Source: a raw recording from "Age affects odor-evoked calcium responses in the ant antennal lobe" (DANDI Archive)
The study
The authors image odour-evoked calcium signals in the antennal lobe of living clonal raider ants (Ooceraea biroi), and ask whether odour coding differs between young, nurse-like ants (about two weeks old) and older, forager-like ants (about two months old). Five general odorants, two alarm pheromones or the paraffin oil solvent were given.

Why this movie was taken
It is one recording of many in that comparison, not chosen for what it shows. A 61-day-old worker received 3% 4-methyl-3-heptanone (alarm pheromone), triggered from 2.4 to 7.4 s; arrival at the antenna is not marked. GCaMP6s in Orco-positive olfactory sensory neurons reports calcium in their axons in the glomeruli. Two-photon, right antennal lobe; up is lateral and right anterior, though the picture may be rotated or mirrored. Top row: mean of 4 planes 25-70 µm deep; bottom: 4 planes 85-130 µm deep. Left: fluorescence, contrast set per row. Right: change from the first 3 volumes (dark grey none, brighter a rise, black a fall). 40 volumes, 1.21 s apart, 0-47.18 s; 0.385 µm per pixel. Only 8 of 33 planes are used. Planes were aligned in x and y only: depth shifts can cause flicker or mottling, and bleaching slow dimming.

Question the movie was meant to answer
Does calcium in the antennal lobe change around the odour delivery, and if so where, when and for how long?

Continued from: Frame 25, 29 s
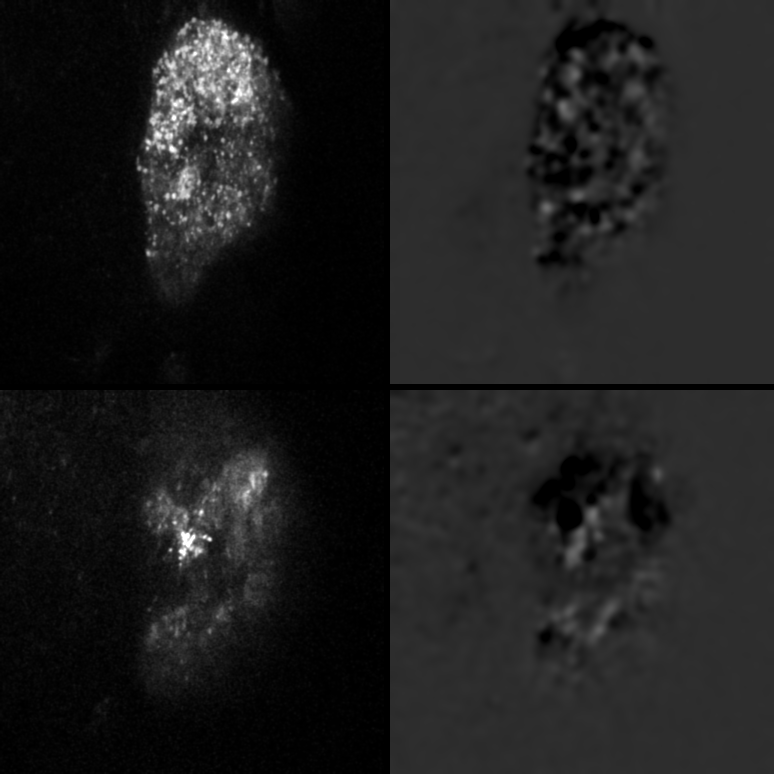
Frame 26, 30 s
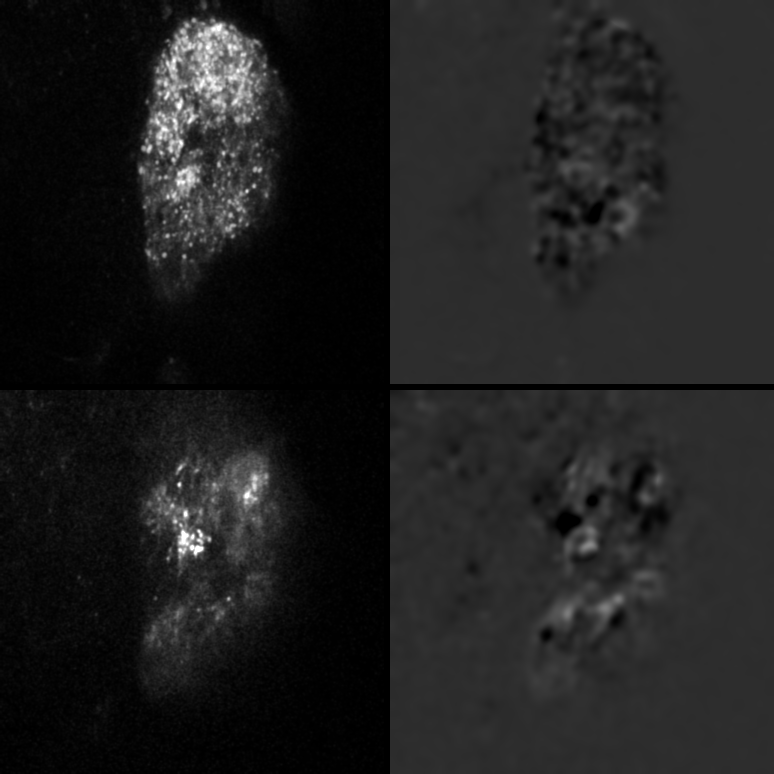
The lobe springs back from its 29 s jump within one volume, so that jump was a brief excursion, perhaps a muscle twitch, rather than a lasting new position. The shallow terminals lose most of their coarse mosaic and the dark cap at the broad end, and the margin band returns as a partial ring around a dark spot, with a loss beside it. The central shallow rise, hidden at 29 s, also returns at reduced height.

In the deep lobe, the far end of the axon cluster recovers its labelled puncta and a faint, streaky rise, while the strip by the dim core returns as bright-dark pairs. With the ring-like rise beside the cluster's remaining loss, this most resembles the deep arrangement at 24 s, before the jump; the shallow lobe is closest to its 23 s state. Scattered axon groups returning together suggest that the tissue revisits preferred positions; recurring spontaneous activity would be less likely to restore these paired edges.

The neighbouring patch only partly recovers, so the slow offset remains beneath the fast movements. No glomerulus shows a delayed pheromone response, though a weak one could be masked.

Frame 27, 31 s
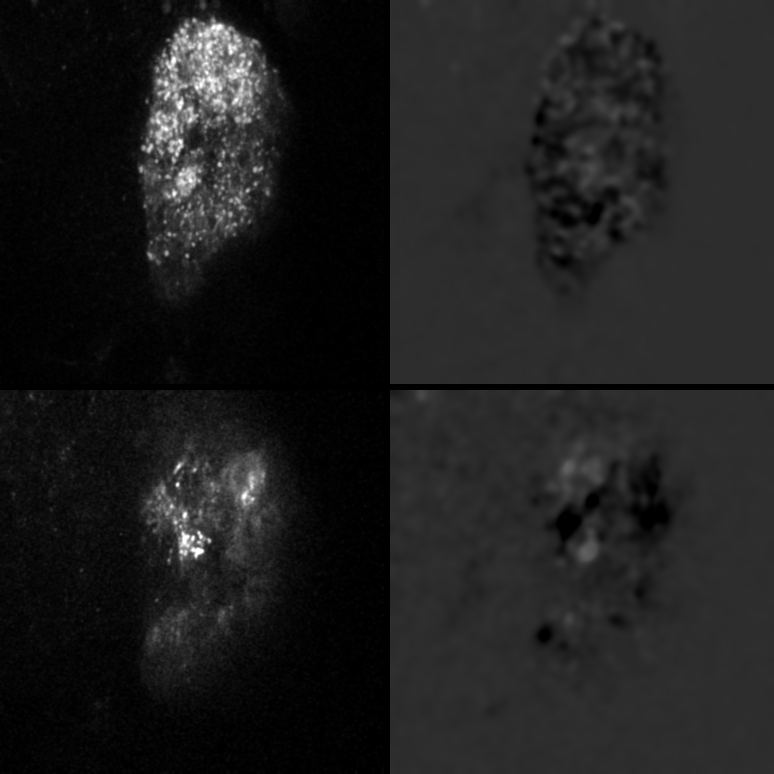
The lobe has moved on from its 30 s arrangement to one closer to the slow offset seen earlier, and the sensory axons again give no sign of a delayed pheromone response. Within one volume, the strip by the dim core vanishes with most of its dark partners, and the shallow margin terminals lose their partial ring, leaving scattered losses. Near-simultaneous loss at both depths again favours movement over GCaMP6s decay.

The deep axon cluster's far end changes from faint streaks to two smoother, compact rises, and the ring-like rise becomes a single patch. Paired streaks probably reflect sideways distortion, whereas these smoother patches suggest that mainly the depth offset remains. They could also suit calcium in a few terminals, but the neighbouring peripheral patch loses its bright edge and darkens at the same time.

The cluster's main loss and a small dark spot across the dim core stay in place, so the underlying displacement outlasts these brief swings.

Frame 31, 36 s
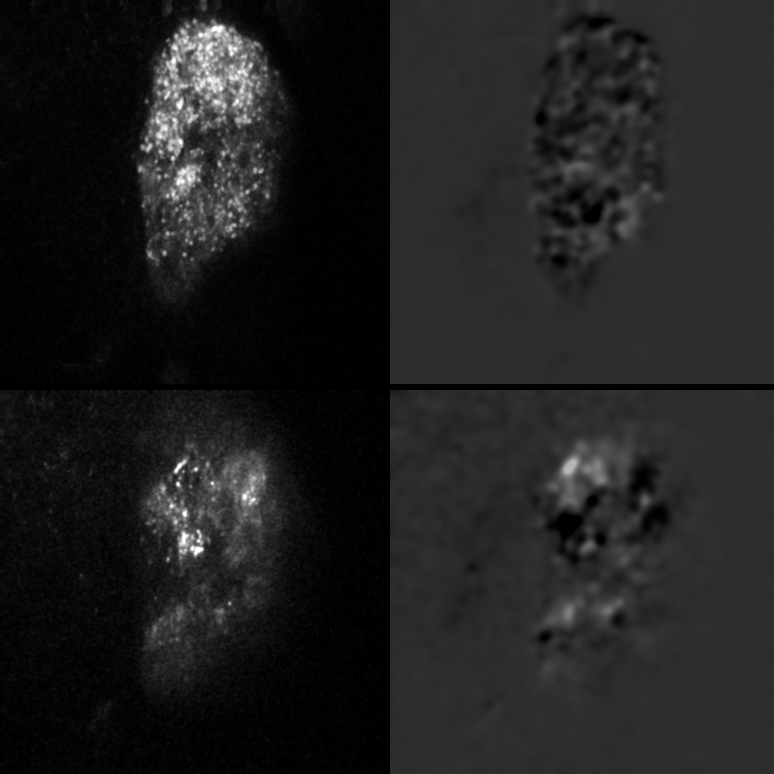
The deep lobe makes one more quick swing and then drifts steadily, which gives the far-end axons their smoothest rise so far. At 33 s their rise vanishes and the strip by the dim core returns. At 34 s they trade places again, faster than GCaMP6s usually dims. From 34 to 36 s the far-end rise builds in place, which would suit calcium accumulating in a few firing axons.

Slow depth drift remains likelier. The curved row of labelled puncta there becomes sharper, the neighbouring patch's loss splits around a bright spot, and dark spots form around the patch beside the cluster. The strip also returns by 36 s, so distant axon groups are changing together again. Shallow terminals grow more mottled from 35 s, and the margin band returns at 36 s.

This is almost 29 s after the trigger ended, so spontaneous firing would be a better neural explanation than a pheromone response. If the far-end rise drops abruptly, that would favour movement.

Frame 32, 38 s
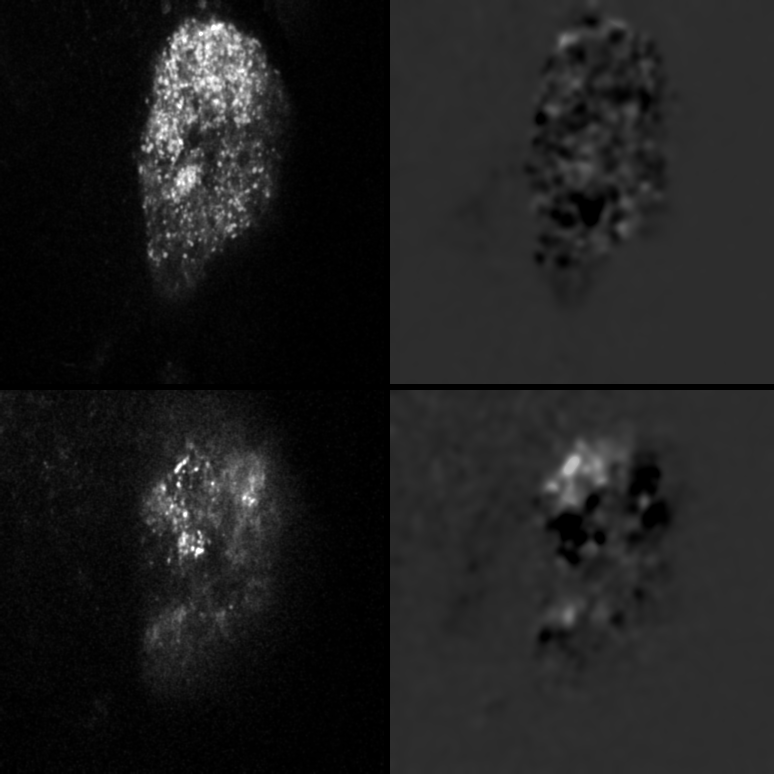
The deep lobe keeps drifting the same way, and the far-end axons hold their rise instead of dropping it. That rise has now built or held from 34 to 38 s, gaining a brighter spot at its outer edge. Its persistence passes the test I set at 36 s, so sustained spontaneous calcium in a few axons remains possible.

The surrounding tissue still favours depth drift, because gains and losses grow together. The axon cluster's losses deepen and merge, swallowing much of the patch beside them, while losses in the neighbouring peripheral patch intensify around the same bright spot. As focus moves along the bundle, some labelled puncta would sharpen while others leave the sampled planes. Inhibition of neighbouring axons could also pair gains with losses, but would not readily explain such fine, fixed edges.

The dim-core strip shrinks, losing most of its second spot, and the shallow margin band weakens. About 30 s after the trigger ended, nothing here points to the pheromone.

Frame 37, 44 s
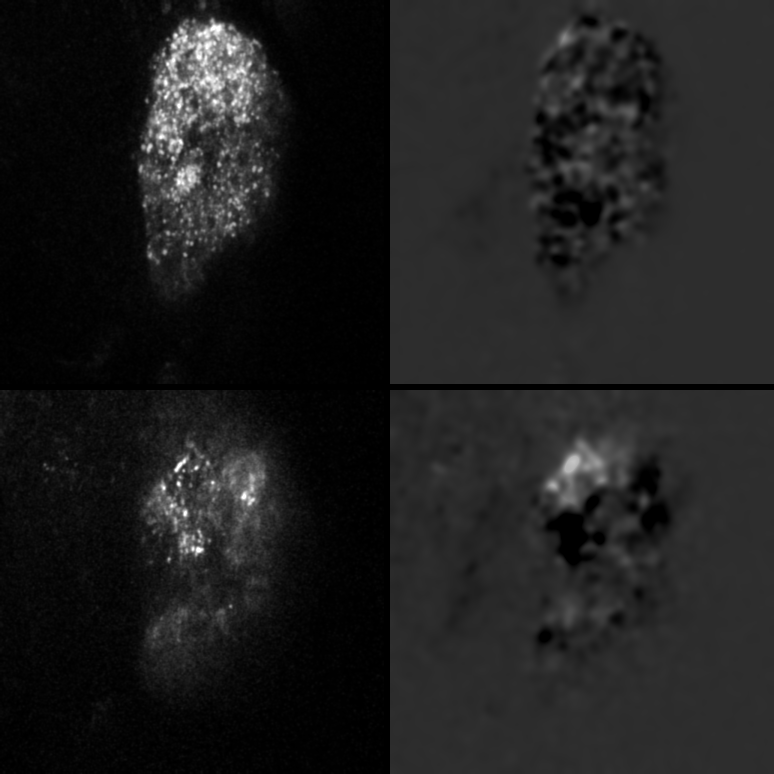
The deep lobe is settling into its displaced position, and the sensory axons still show no delayed response to 4-methyl-3-heptanone. The far-end rise weakens at 39 s while the dim-core strip and its second spot strengthen, then recovers by 41 s as the strip fades. This weaker version of the earlier exchange suggests small rocking around a lasting offset, which would also explain why the rise passed my persistence test without sustained firing.

By 44 s the far-end rise has resolved into fine lines and spots that match labelled axons, as if part of the bundle had come into focus. The axon cluster's losses have fused over the patch beside them, while one part of the neighbouring peripheral patch's loss eases.

The shallow margin band returns only at 40 s, and losses then spread among terminals along one side of the lobe. Drift probably dominates, with bleaching perhaps adding to it. Spontaneous calcium at the far end cannot be excluded, but this is over 36 s after the trigger ended.

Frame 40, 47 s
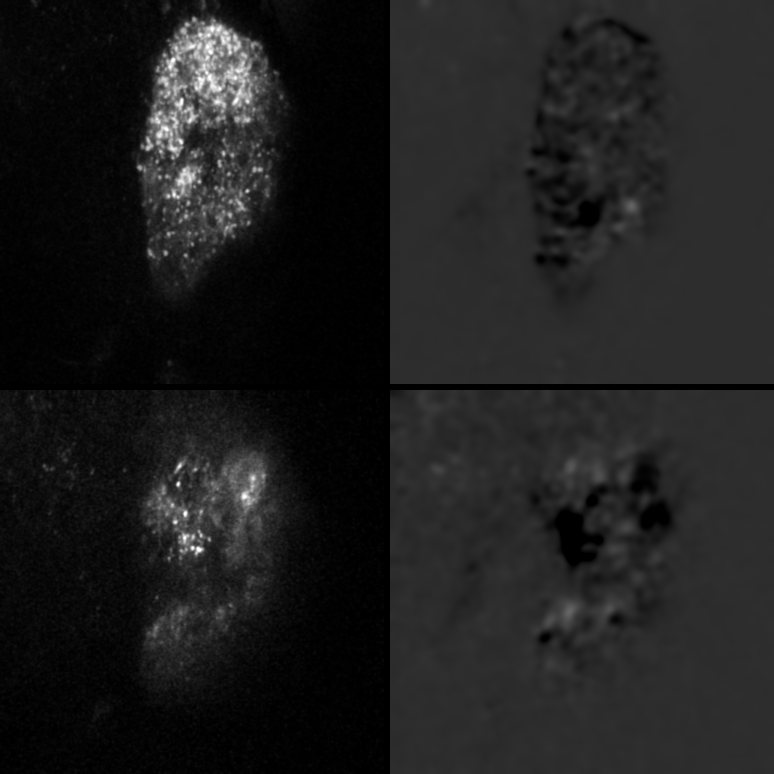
The far-end axons lose their long-lived rise in a single volume, which points to displaced tissue rather than sustained firing. The rise weakens only slightly from 44 to 46 s, then almost vanishes at 47 s along with the sharp fibres and puncta beneath it, faster than GCaMP6s usually dims. At the same step the shallow terminals lose much of their mottling, keeping losses mainly along one side and at one dark spot, while the dim-core strip brightens modestly. The lobe was therefore not settling at 44 s; it can still swing abruptly.

The axon cluster's main loss and that of the neighbouring patch remain, so a slow offset outlasts this swing, probably with some bleaching.

Over the recording, one change fits the odour best: the central shallow rise, which starts by 6 s, stays strong to about 13 s and then declines slowly. It probably reflects a small calcium response in one glomerulus, but a reduced rise lingers to 45 s and is near baseline by 46–47 s, so part of it may be depth offset. The deep lobe shows no clear response. A weak one could be masked by movement, and a few responsive glomeruli could lie in the unsampled planes.

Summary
Orco-positive sensory neurons in the antenna carry odour information along axons into antennal lobe glomeruli, where spikes admit calcium that GCaMP6s reports. In this 61-day-old worker, one shallow group of terminals near the lobe's centre brightens during delivery of 4-methyl-3-heptanone, while most other changes look mechanical. The central patch, about 7 µm wide, is flat to 5 s, rises at 6 s and stays roughly 25–35% above baseline in its core to about 13 s while its surroundings stay near baseline; it then declines slowly. In the deep lobe, a strip beside the dim core rises at 4–5 s and fades by 6 s, and axons at the far end of the deep cluster rise at 7 s, then give way to the strip at 8 s. These groups often exchange within one 1.21 s volume, usually too fast for GCaMP6s to dim, and sometimes rise together. Shallow and deep tissue jump together at 28–30 s. The far-end rise lasts from about 34 to 46 s, weaker at 39–40 s, then collapses at 47 s. Losses in the deep cluster and neighbouring patch grow overall, probably through depth drift with some bleaching.

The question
Probably yes, but weakly and in one place. The central shallow rise starts about 2.4–3.6 s after the 2.4 s trigger, during delivery, and is the most distinct step-like local rise in these planes at any time. A strong isopropanol response in a young ant of this dataset began with a similar delay and took more than 10 s to halve, so a slow course is plausible. The rise keeps its place while the deep lobe swings, but drops out in the larger shifts at 19 and 29 s. A reduced rise lingers at 23 and 31 s and on to 45 s, so its end, and any part due to depth offset, cannot be separated. In another pheromone trial of this ant the same place did not hold a rise, though its depth was less steady. The deep rises at 4–8 s have suitable timing, yet they vanish and return with paired bright-dark edges and recur long after delivery. Movement could hide weak signals, and 25 planes are unseen.

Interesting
1. The lobe seems to revisit certain positions, with similar deep arrangements at 24 and 30 s. Muscle activity or haemolymph pumping could drive this. I am fairly confident of movement, not of its cause. An isopropanol trial of the same ant shows larger shifts that begin before delivery, so the pheromone is not needed for them. Faster imaging with a calcium-insensitive marker and muscle recording could test the cause.

2. The deep axon cluster and neighbouring patch end about 40% below baseline, whereas the labelled lobe as a whole dims by only about 10%. Bleaching alone therefore cannot explain these losses, and drift is likeliest; presynaptic inhibition would be more interesting, but my confidence in it is low. Registering all 33 planes in depth, then repeating with GABA receptors blocked, could separate these.

3. The central shallow rise could be one glomerulus tuned to this pheromone. My confidence is moderate, because it is small and was not repeated. A second, fainter shallow rise near the lobe's side, from about 8 s, lies where a clearer rise appears in another pheromone trial of this ant and not in its isopropanol trial. That match is only slightly better than chance alignment, so confidence is low. Repeated pheromone and solvent trials, with glomeruli tracked through the full volume, would show which recurs.

